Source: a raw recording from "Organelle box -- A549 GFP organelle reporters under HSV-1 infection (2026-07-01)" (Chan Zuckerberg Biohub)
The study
Live A549 human lung adenocarcinoma cells, each well carrying one GFP-tagged organelle marker, are filmed uninfected or infected with mCherry-tagged herpes simplex virus 1 (MOI 3) on a spinning-disk confocal. The collection allows organelles to be compared with and without infection.

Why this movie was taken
It is one field of the uninfected control, well A2 (9 fields with this marker; 16 infected fields are in well B2). Four panels show the same field. Top left: GFP-tagged H2BC21, marking chromatin, as a maximum projection that may not span the cells' whole depth. Top right: label-free phase, one plane, reconstructed from brightfield. Bottom left: the virus's mCherry channel, one plane; no virus was added to this well. Bottom right: Hoechst (DNA), one plane. Scale 0.351 µm per pixel. There are 7 frames, every 3 h from 0 to 18 h, timed from virus addition to the infected wells. Cells can move, divide or detach unseen between frames. Fluorescence is shown at fixed contrast with gamma 0.7, and the brightest parts can saturate. Bleaching, drift and focus are not corrected. Fields of one well may overlap and are not independent replicates.

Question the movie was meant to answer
Without virus, how do chromatin, nuclei, cell shape and cell number look over 18 h, as a baseline for the infected fields?

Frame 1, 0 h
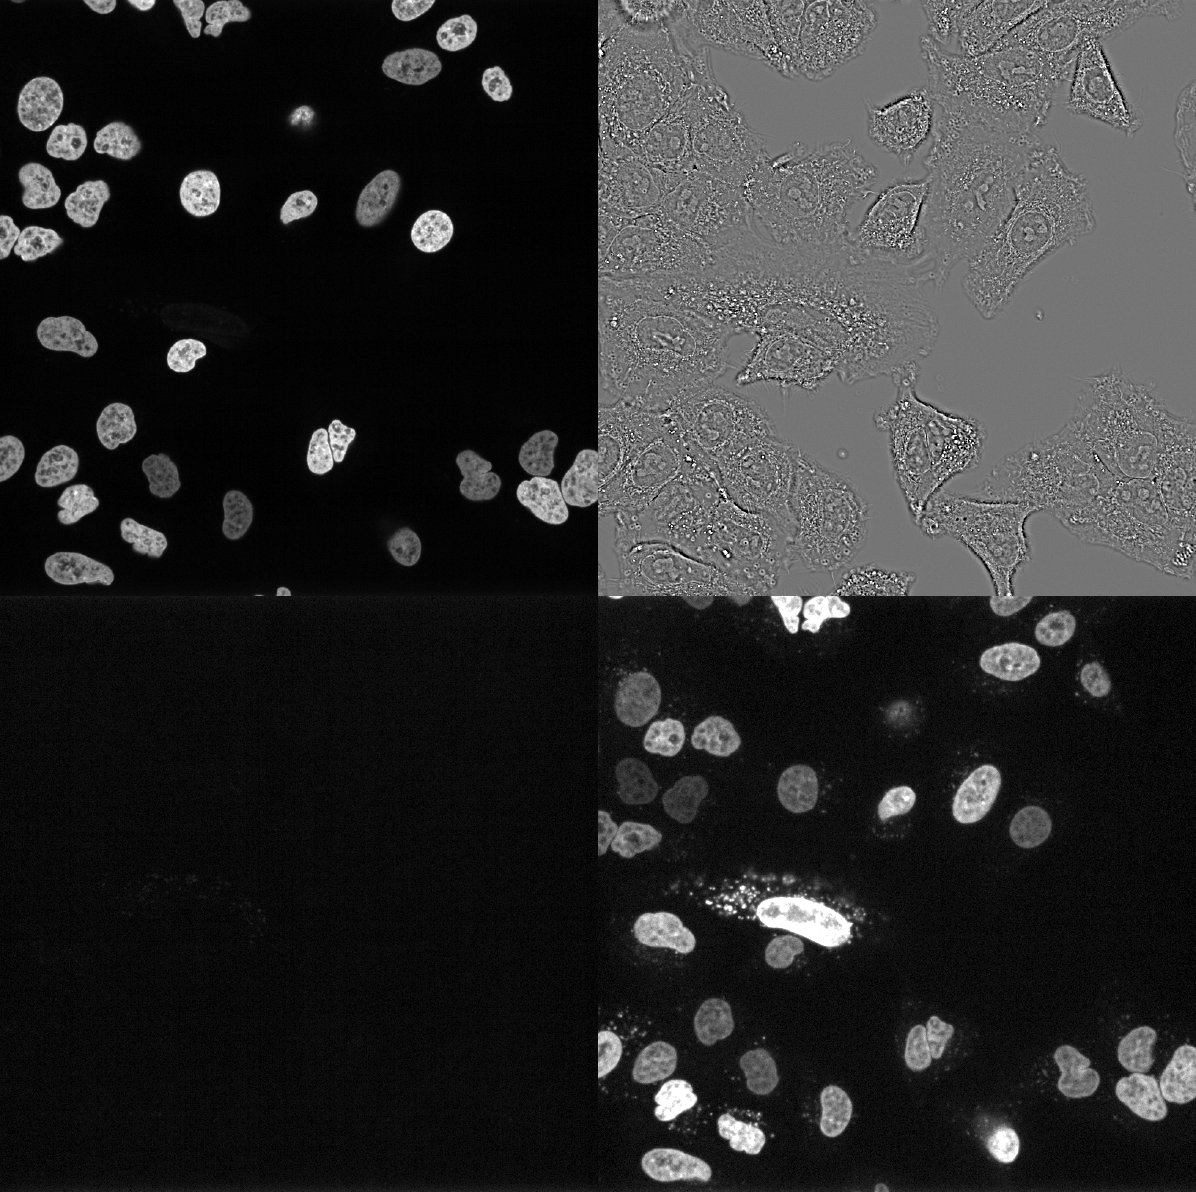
These are A549 lung carcinoma cells, an epithelial line that spreads on the dish, crawls and divides roughly once a day in good culture. H2B-GFP is built into nucleosomes, so it reports how DNA is packed: diffuse in open chromatin, denser in heterochromatin, and largely missing from nucleoli. In other work, HSV-1 replication compartments expand inside the nucleus and push host chromatin to its edge (PMC5378911). This uninfected field shows what nuclei and growth do without that pressure.

At the start nearly all visible cells are in interphase, with no clear metaphase or anaphase figure, and about a fifth of the substrate is bare. Nuclei are round, oval or lobed, with mottled chromatin and dark nucleolar gaps. One rounded cell at the upper left edge could be mitotic, but it lies mostly outside the field and shows no chromatin there. Cells form flat islands with room between them to spread and multiply. Two closely apposed nuclei appear to share one compact outline: a binucleate cell, recent daughters, or two tightly packed neighbours.

Cells differ already. H2B-GFP level varies, probably through expression, and Hoechst varies independently, perhaps through dye uptake and efflux as well as DNA content. One very large, spread cell has an elongated, intensely Hoechst-stained nucleus, almost no H2B-GFP and many cytoplasmic granules; it may be polyploid or senescent-like. Its faint mCherry-channel specks are probably autofluorescence or bleed-through, since no virus was added.

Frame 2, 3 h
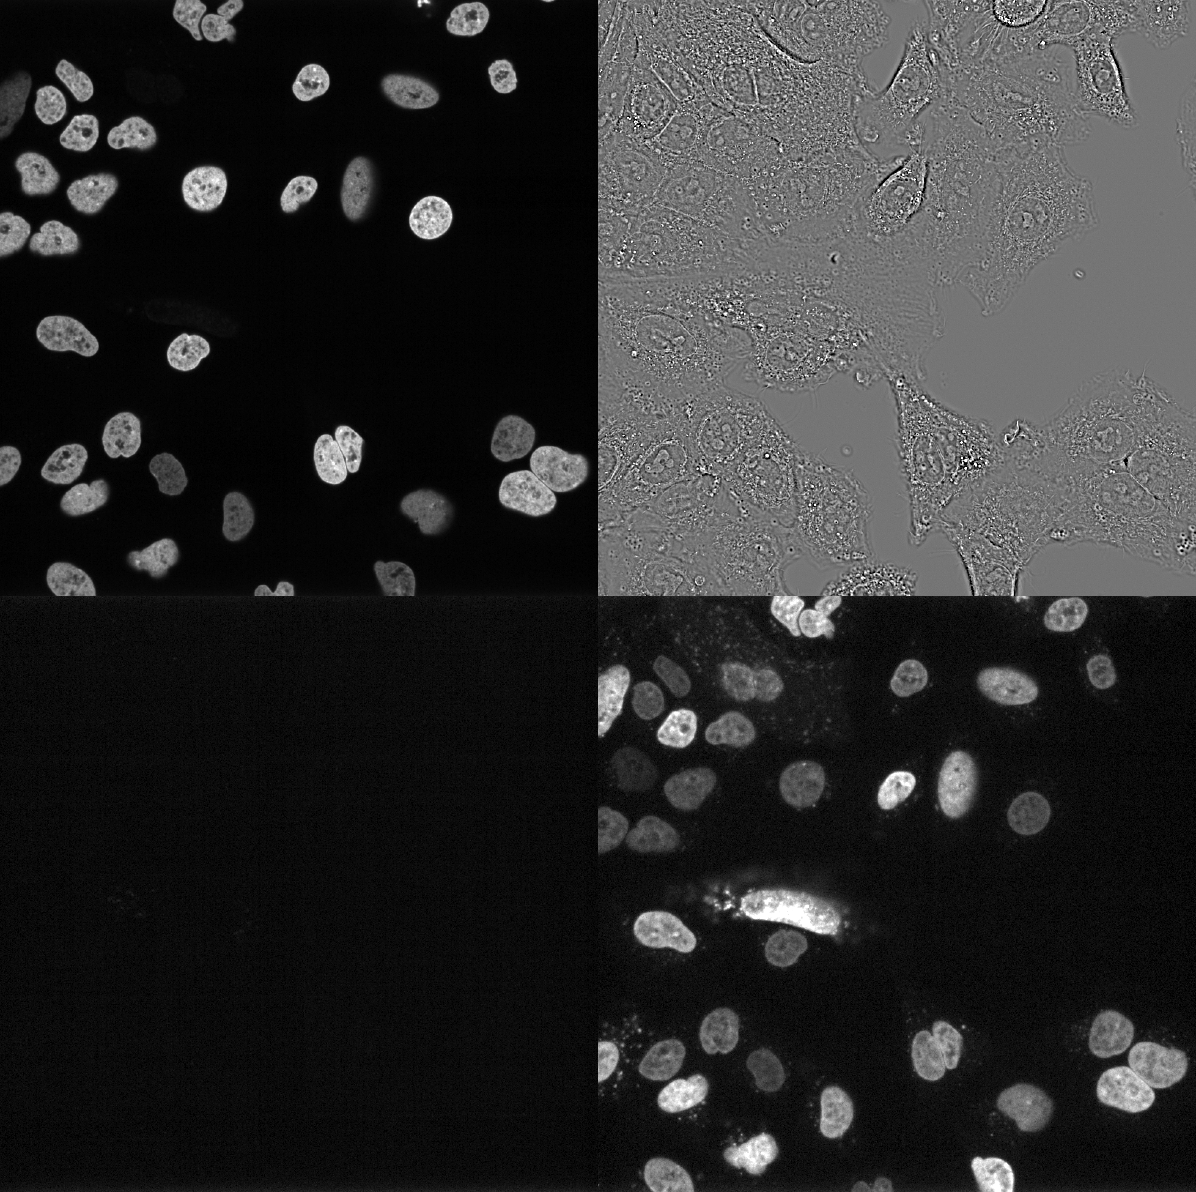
The population is spreading, crawling and probably dividing. In the upper left island, one large nucleus has been replaced by two about half its area, with similarly modest Hoechst staining and equal H2B-GFP, which fits a mitosis completed between frames, though migration could mimic it. At the top edge, a rounded cell holds a compact, bright H2B-GFP clump in place of an interphase nucleus, probably condensed mitotic chromosomes, but most of it is out of view.

Cells are also flattening. The compact cell in the upper gap has elongated and its small, blurred nucleus is now broader and sharp, as expected when a thick cell lowers its nucleus toward the substrate. The two apposed nuclei have smoothed and enlarged as their cytoplasm spread. They still lie within one visible outline, but they already differ: one has large nucleolar gaps and the other almost none. Phase alone cannot separate a binucleate cell from two close neighbours.

A broad cell with two adjoining, nearly H2B-GFP-negative nuclei has spread in from the upper edge, helping to close the gap there; the rounded cell at that edge is gone, and whether the two are related cannot be told. Interphase chromatin elsewhere stays mottled and fills the nuclei.

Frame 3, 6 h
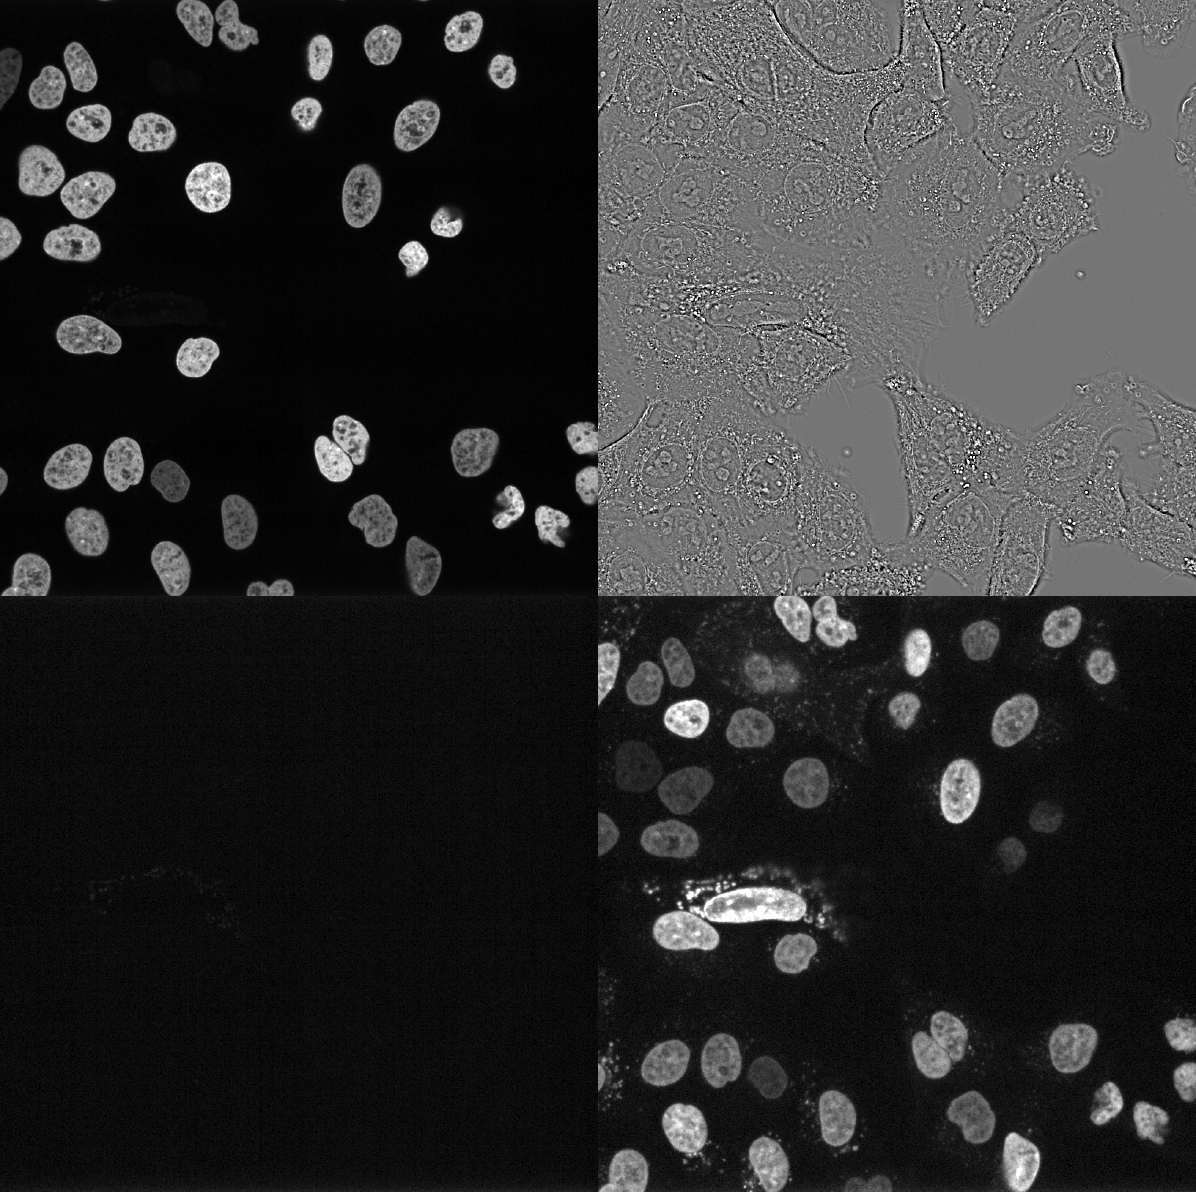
Several cells have completed mitosis since 3 h. The round, H2B-GFP-bright, Hoechst-dim nucleus beside the open substrate is gone. Two nuclei of half its area with the same signature sit there instead, in two compact neighbouring cells, which points strongly to daughters. In the lower right island, the two large apposed nuclei have probably both divided, because two pairs of small nuclei now lie nearby, one pair crumpled and dense. Early G1 nuclei are small and misshapen while chromatin decondenses and the envelope expands. Anaphase itself fell between frames, and some nuclei may have migrated in.

The rounded cell at the top edge is gone. An interphase nucleus lies below its former position, but crawling nearby obscures lineage.

The two apposed nuclei still sit within one visible outline, but their chromatin keeps differing, one smooth and one with large nucleolar gaps, so their relationship stays open. The giant cell remains undivided, and its perinuclear granules appear in the Hoechst, mCherry and faintly the GFP channels, favouring broad autofluorescence such as lipofuscin.

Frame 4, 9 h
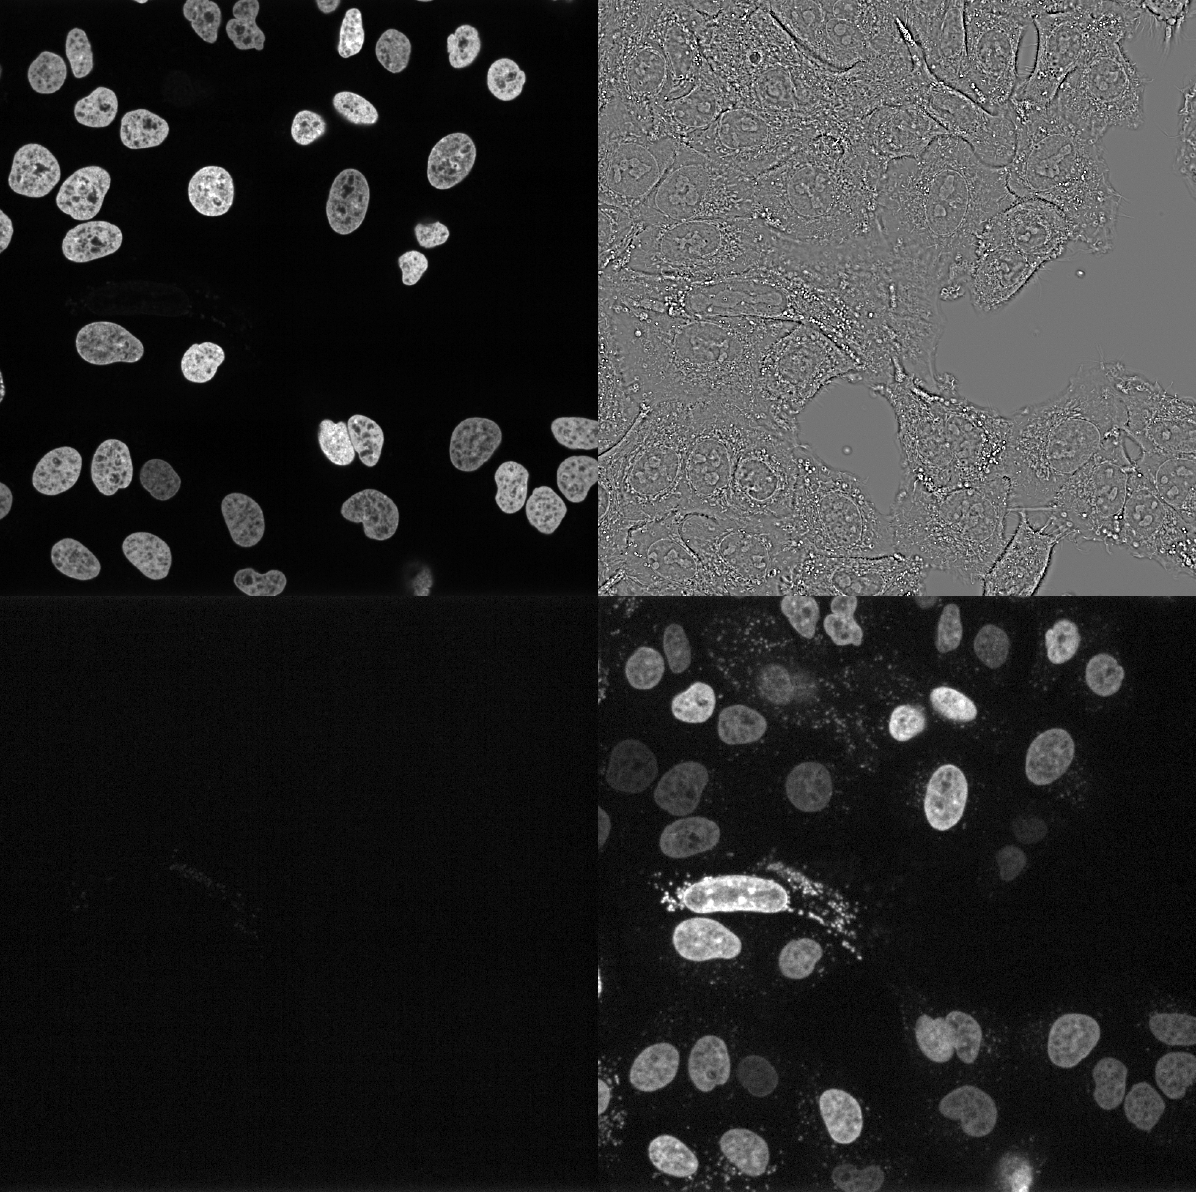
The cells now look more like they are regrowing after division than dividing again. In the lower right island, the crumpled pair has become two smooth, larger nuclei with mottled chromatin and nucleolar gaps, and the neighbouring pair has also enlarged. This supports the G1 reading: chromatin has decondensed and the envelopes have expanded within 3 h. The Hoechst-dim daughters remain small, though the upper one has lost its dense, lopsided look.

The sheet keeps spreading. Upper right cells have pushed broad lamellae onto open substrate, and cells around the gap below the giant cell have narrowed it to a small hole. Near the top, nuclei have rearranged as cells elongated and crawled, so their lineage is uncertain.

At the bottom edge, one cell has narrowed and its nucleus is compact and blurred, probably lifted above the focal plane. It may be rounding for mitosis, retracting or detaching.

The two-nucleus cell's nuclei now press or overlap, still within one outline. The giant cell has not divided, and its autofluorescent granules have shifted into a trailing arc.

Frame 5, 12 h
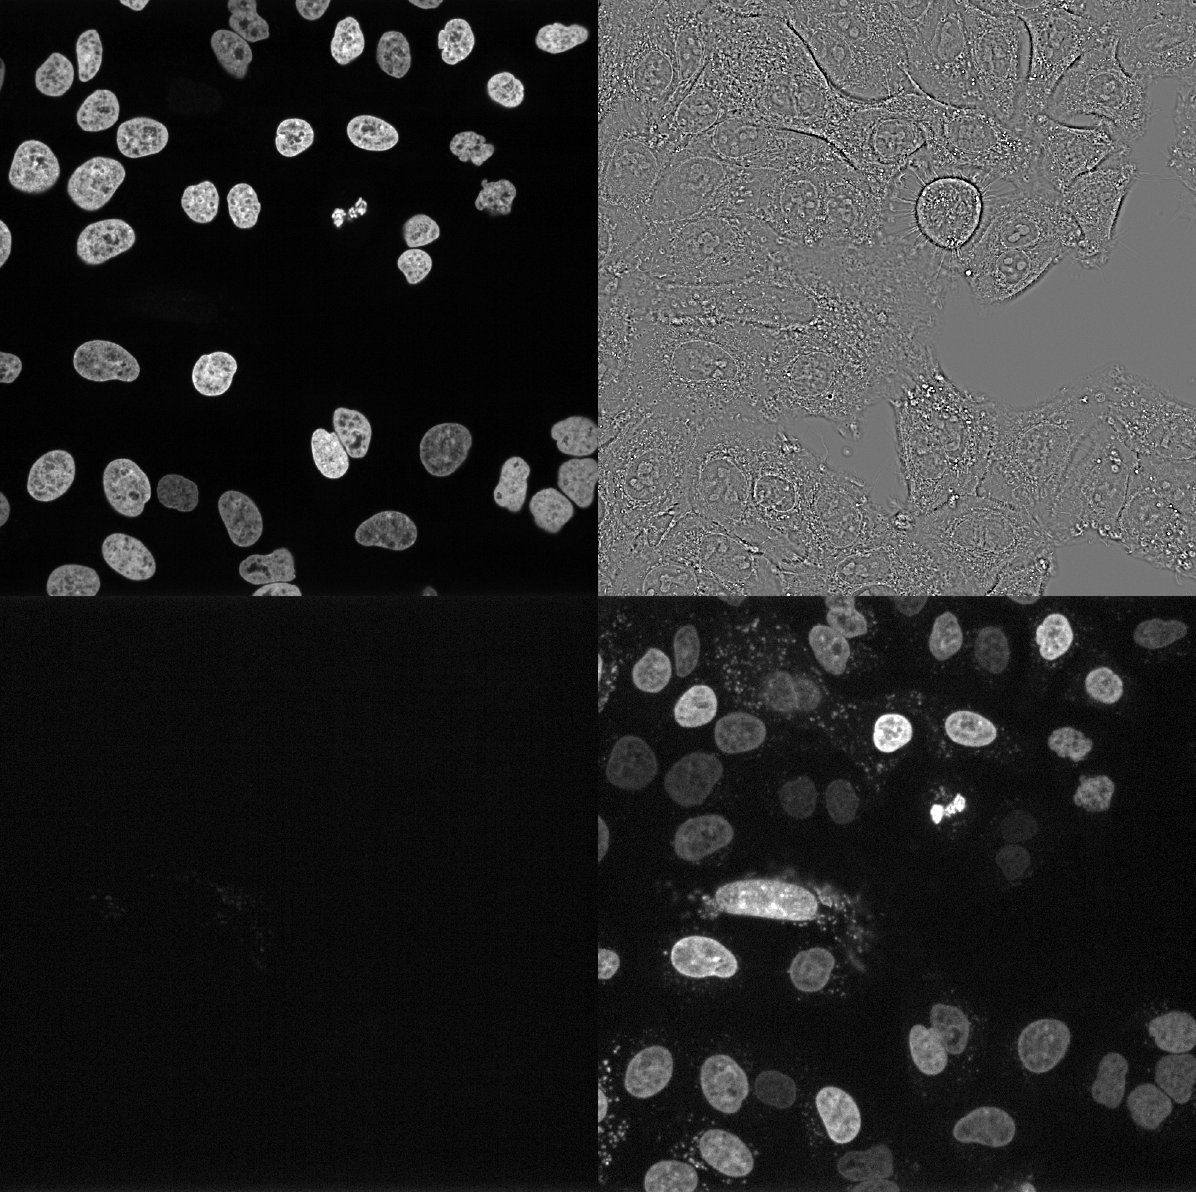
Mitosis is visible in the field again, with unsynchronised cells caught at different stages. Beside the Hoechst-dim daughters, the cell with the large oval, Hoechst-bright nucleus has rounded up, and retraction fibres still tie it to the dish. Its H2B-GFP and Hoechst now coincide in small, intense clumps, probably prometaphase or metaphase chromosomes. The imaged depth may miss part of the set, so alignment cannot be judged. The smooth, unblebbed outline argues against apoptosis.

To the right, a large nucleus has given way to two lobed, crumpled ones of about half its area, most likely daughters just rebuilding their envelopes. Near the centre, a round nucleus has been replaced by two smooth, mottled ones that match each other in H2B-GFP and Hoechst, probably daughters further into G1.

The earlier Hoechst-dim daughters are rounder and show nucleoli, so they recover more slowly than the lower right pair. The two apposed nuclei are undivided but have diverged: one is smooth, with nearly twice its partner's mean Hoechst signal in the imaged plane, as if further through the cell cycle, though focus could contribute. The giant cell is also undivided. The bottom-edge cell's nucleus is almost out of view, leaving its fate unknown.

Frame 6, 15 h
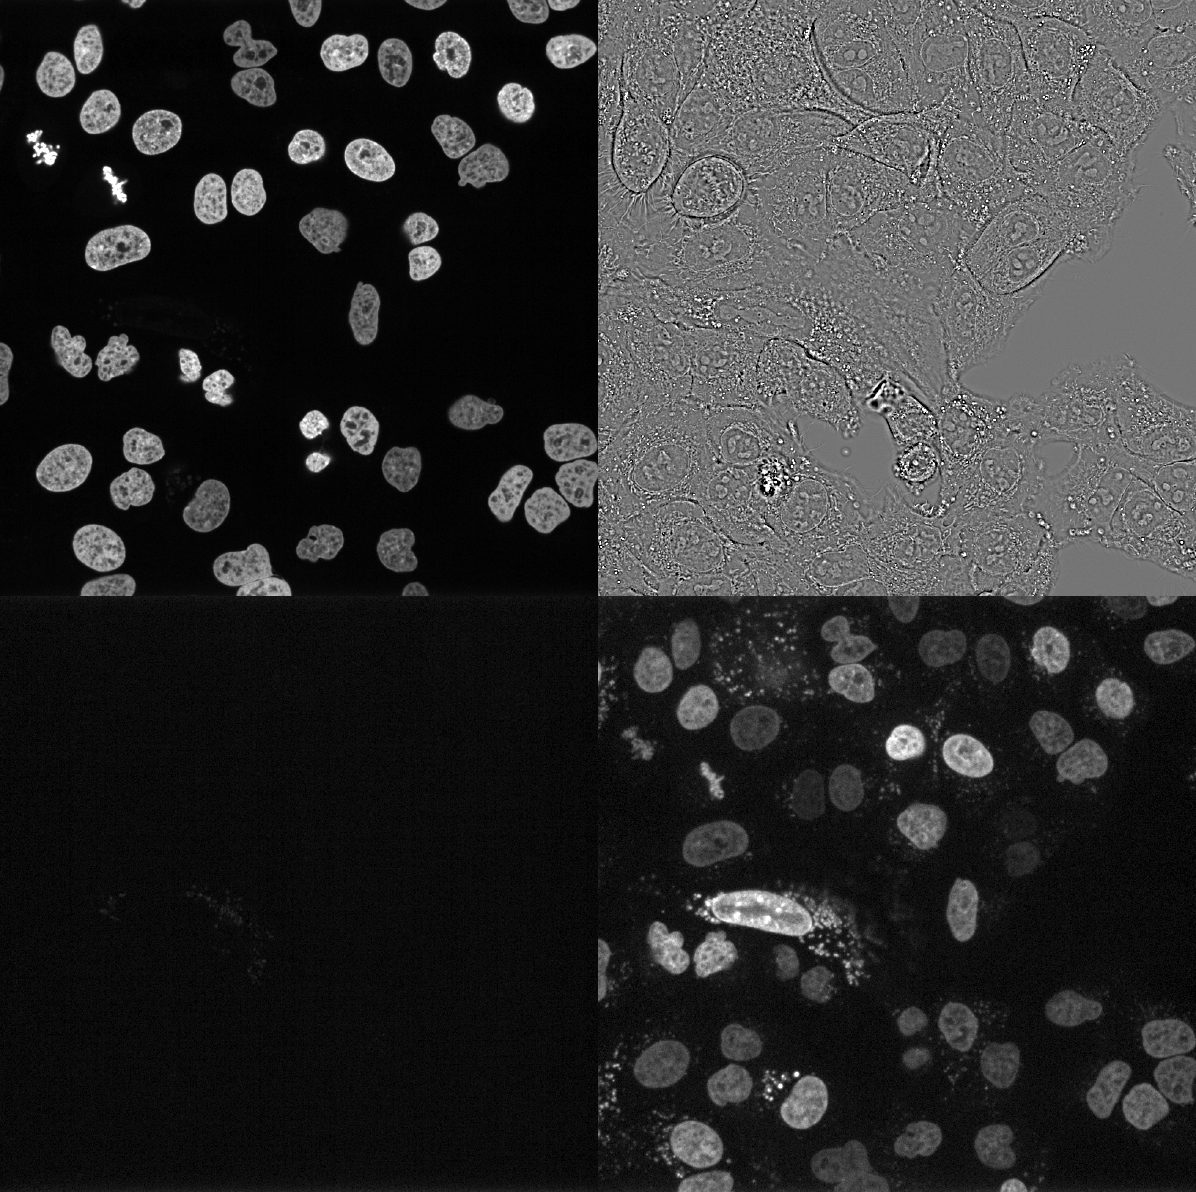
Mitosis has become more frequent, and chromatin is caught at several stages. Two large, Hoechst-dim interphase nuclei at the upper left have condensed: one is a narrow H2B-GFP bar in a rounded cell with retraction fibres, probably a metaphase plate seen edge-on; its neighbour is an irregular clump, probably prometaphase. The rounded cell from 12 h has gone, and two similar nuclei below its site are probably its daughters, one now at the open edge.

Below the giant cell, three single nuclei have given way to pairs, most of them lobed, matching fresh daughters. Two more such pairs farther right are likely.

Of the two apposed nuclei, one persists with its large nucleoli while the other has become two small, dense ones. Nuclei sharing a cytoplasm usually enter mitosis together, so these were probably separate neighbouring cells. The new pair's refractile cells look post-mitotic, though early death remains possible. A faint H2B-GFP strand runs between the pair, probably a chromatin bridge or trailing chromosome from incomplete separation.

Nearby, a nucleus dim in H2B-GFP and Hoechst has disappeared where granular, refractile material with faint specks in both channels now sits, suggesting death without virus. The crumpled upper-right pair has smoothed, supporting G1 recovery. The giant cell remains undivided.

